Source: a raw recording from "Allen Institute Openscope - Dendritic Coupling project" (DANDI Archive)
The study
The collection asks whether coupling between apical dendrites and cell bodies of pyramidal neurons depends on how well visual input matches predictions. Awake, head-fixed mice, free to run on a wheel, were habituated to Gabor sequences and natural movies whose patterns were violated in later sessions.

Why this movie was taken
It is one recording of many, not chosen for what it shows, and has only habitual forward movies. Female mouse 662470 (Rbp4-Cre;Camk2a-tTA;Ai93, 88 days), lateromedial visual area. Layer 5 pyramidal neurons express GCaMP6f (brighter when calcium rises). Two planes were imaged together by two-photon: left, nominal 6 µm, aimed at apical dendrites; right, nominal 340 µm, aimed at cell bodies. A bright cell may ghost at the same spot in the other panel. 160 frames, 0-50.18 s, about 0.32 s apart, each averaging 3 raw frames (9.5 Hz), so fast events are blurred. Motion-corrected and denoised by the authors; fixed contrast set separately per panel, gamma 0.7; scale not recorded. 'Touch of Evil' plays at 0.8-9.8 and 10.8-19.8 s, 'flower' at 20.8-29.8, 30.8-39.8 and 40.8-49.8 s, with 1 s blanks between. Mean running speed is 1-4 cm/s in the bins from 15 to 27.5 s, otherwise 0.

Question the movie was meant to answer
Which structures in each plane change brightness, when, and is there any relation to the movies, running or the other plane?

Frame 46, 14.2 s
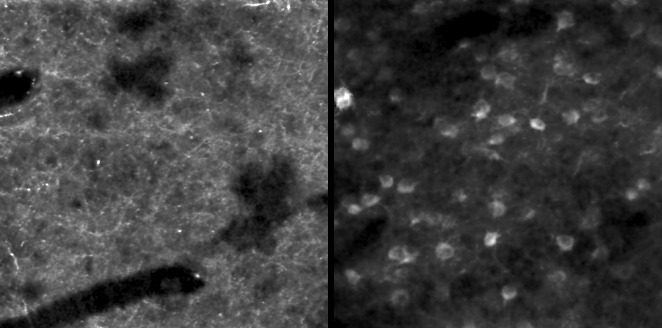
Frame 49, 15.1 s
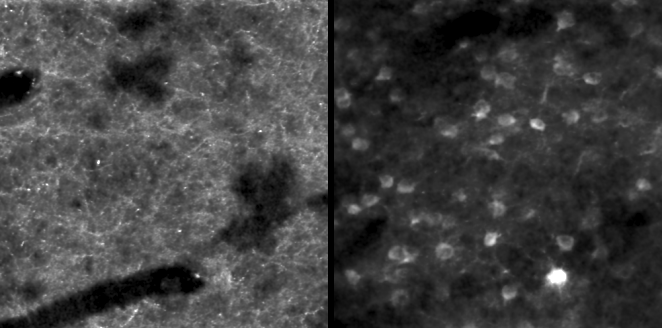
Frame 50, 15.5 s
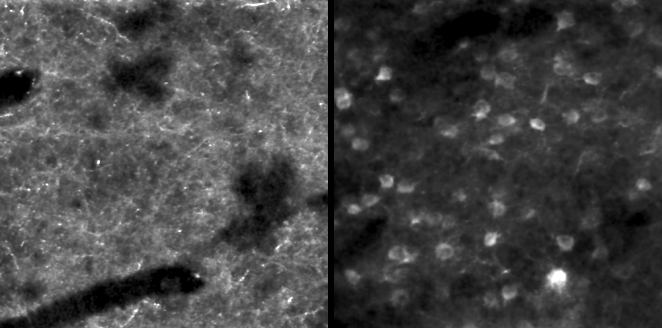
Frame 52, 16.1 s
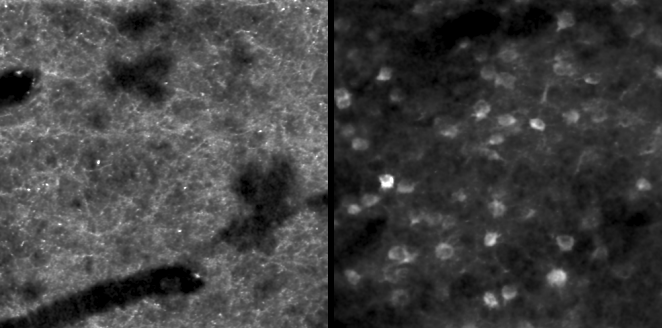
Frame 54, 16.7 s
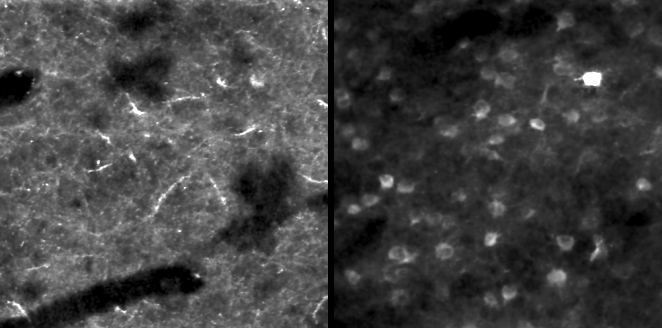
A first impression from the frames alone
A recurring branch group follows an overlapping patch, not the ring soma it touches. The same branches light at 13.3, 32.8, 39.1, 41.3-42.9 and 44.5 s, each time with the bright patch and sideways process. The ring's own bursts (2.5, 7.9, 10.7 s) come without the branches, and the branches lie away from the ghost position. Repetition makes a shared cell or a shared input likely. The dissociation suggests two overlapping cells, or one cell whose patch is a dendrite or axon-side compartment firing separately from the soma. The second reading would be unusual.

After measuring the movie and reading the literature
Surface branches follow a crossing dendrite, not the ring
In three recordings of one mouse over ten days, a group of branches near the brain surface brightened together with a thin process that crosses one deep cell, in 11 of 14 branch peaks, and not with that cell's own bursts, so the branches most likely belong to a second, overlapping cell.

Layer 5 neurons carry apical tufts near the surface, and this dataset asks how tightly tuft and cell body are tied. The first reader saw surface branches follow a bright patch on a ring-shaped soma but not the ring, and proposed two overlapping cells or one cell with a separately firing compartment.

What cannot be settled comes first. No z-stack or stimulation exists here, so no process was traced to a soma. The pairing is not one-to-one: across three clips of this mouse, 11 of 14 branch peaks came with the deep process and 3 did not.

All six listed events are present, from 13.3 to 44.5 s. Branch and patch correlate at 0.92 with no lag at 0.32 s sampling; the ring reaches 0.23 and nothing once the process is removed. Ring bursts at 2.5 and 10.7 s leave the branches dark; near 8 s the branch region rises without the process.

The patch is a narrow bent process along the ring's lower edge. A second process, a thin downward one and a diffuse haze beside the ring share its timing. The haze follows the slow sum of process activity on days 88 and 95 beyond shifted controls, but on day 85 only marginally, and it steps clearly in just 4 of 11 events. That it is an out-of-focus soma is a guess, about 65%.

With positions carried over by registration, day 95 repeats the pairing in 3 of 3 branch peaks, and 2 of 2 strong ring bursts recruit neither branches nor, after spillover removal, the process. Day 85 is weak: only the beaded branch beats chance. Searching the whole deep panel for the best match to the branches lands on or within about 6 px of the process in 3 of 3 clips; none of 236 distant hot spots does as well. The reverse search is not specific.

Averaging three raw frames hides order below 0.3 s, and the 50 s excerpts give few events, but neither would make two distant places brighten together repeatedly. Ghosts are weak and fall elsewhere; lateral motion is negligible; axial motion and denoising were not tested.

I favour two overlapping cells, about 85%, for this one pair in one mouse. Tight coupling within L5 neurons and the overlap hazard are published (PMC6974354; PMC8815790). What remains new is only the instance; its use is as a warning that a soma mask on this ring would mix in another neuron's dendrite. Uneven participation of the second process is an untested leftover.

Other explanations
1. One cell, with a dendrite or axon-side compartment firing apart from its own ring soma: about 6%. For: the process touches the ring; no trace excludes it. Against: co-active processes and haze lie outside the ring; 5 of 5 ring bursts leave the corrected process dark, whereas sparse-label work finds almost all L5 tuft events in the soma (PMC6974354).
2. Process and branches are different cells with shared input: about 8%. For: no anatomical trace; surface-deep co-activity is common. Against: fixed positions stay the best match in 3 of 3 clips with three stimulus sets, 0 of 236 distant hot spots as good.
3. Crosstalk: below 1%. Ghosts fall at the same pixel; branch centres are tens of px away in all three clips and the panels shifted differently between sessions.
4. Motion or denoising: below 1% for the pairing. Lateral shift <=0.1 px. Axial motion and the authors' denoising were not testable; the two panels are separate denoised files.

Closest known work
Nearest: PMC6974354 (opened, passages). L5 tuft branches of one neuron correlate at mean r=0.92, almost all tuft events appear in the soma, and overlapping neurites can be mistaken for local dendritic activity. Same: tight tuft coupling and the overlap hazard. Different: sparse labelling with reconstruction in V1; here dense labelling in LM, no reconstruction.
PMC8815790 (opened, passages): crossing dendrites, axons and neighbours put false transients into a neuron's trace, with an example from a dendrite. Same contamination; no tuft plane.
PMC10192216 (opened, passages): multi-day soma and dendrite planes with day matching; no same-cell linkage.
PMC10860604 (opened, passages): as above, not the same neurons.
PMC13537764 (opened, passages): dense L5 tuft segmentation, notes independent hemi-trees may split.
PMC6821494 (search opening only): most dendritic transients coincide with global events.
Left as new: only this instance, a deep process and tuft group re-found as a pair over ten days in LM.

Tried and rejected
Ring as driver of the branches: rejected. Lateral motion: rejected. Ghosting: present but weak and misplaced; one day 95 deep spot (388,120), r=0.78, lies near the expected ghost of the Y branch. Seeding from the process and counting correlated surface area: not specific. Seeding from the branches: specific; in the main movie this is partly circular, since branches and process were picked from the same events, so days 95 and 85 carry the test. Pattern similarity dipped at two event frames (main 125, 0.83; day 85 frame 75, 0.87; medians 0.96, 0.95); no lateral shift was found and the dips are unexplained. Locking to movie frames or running was not tested.

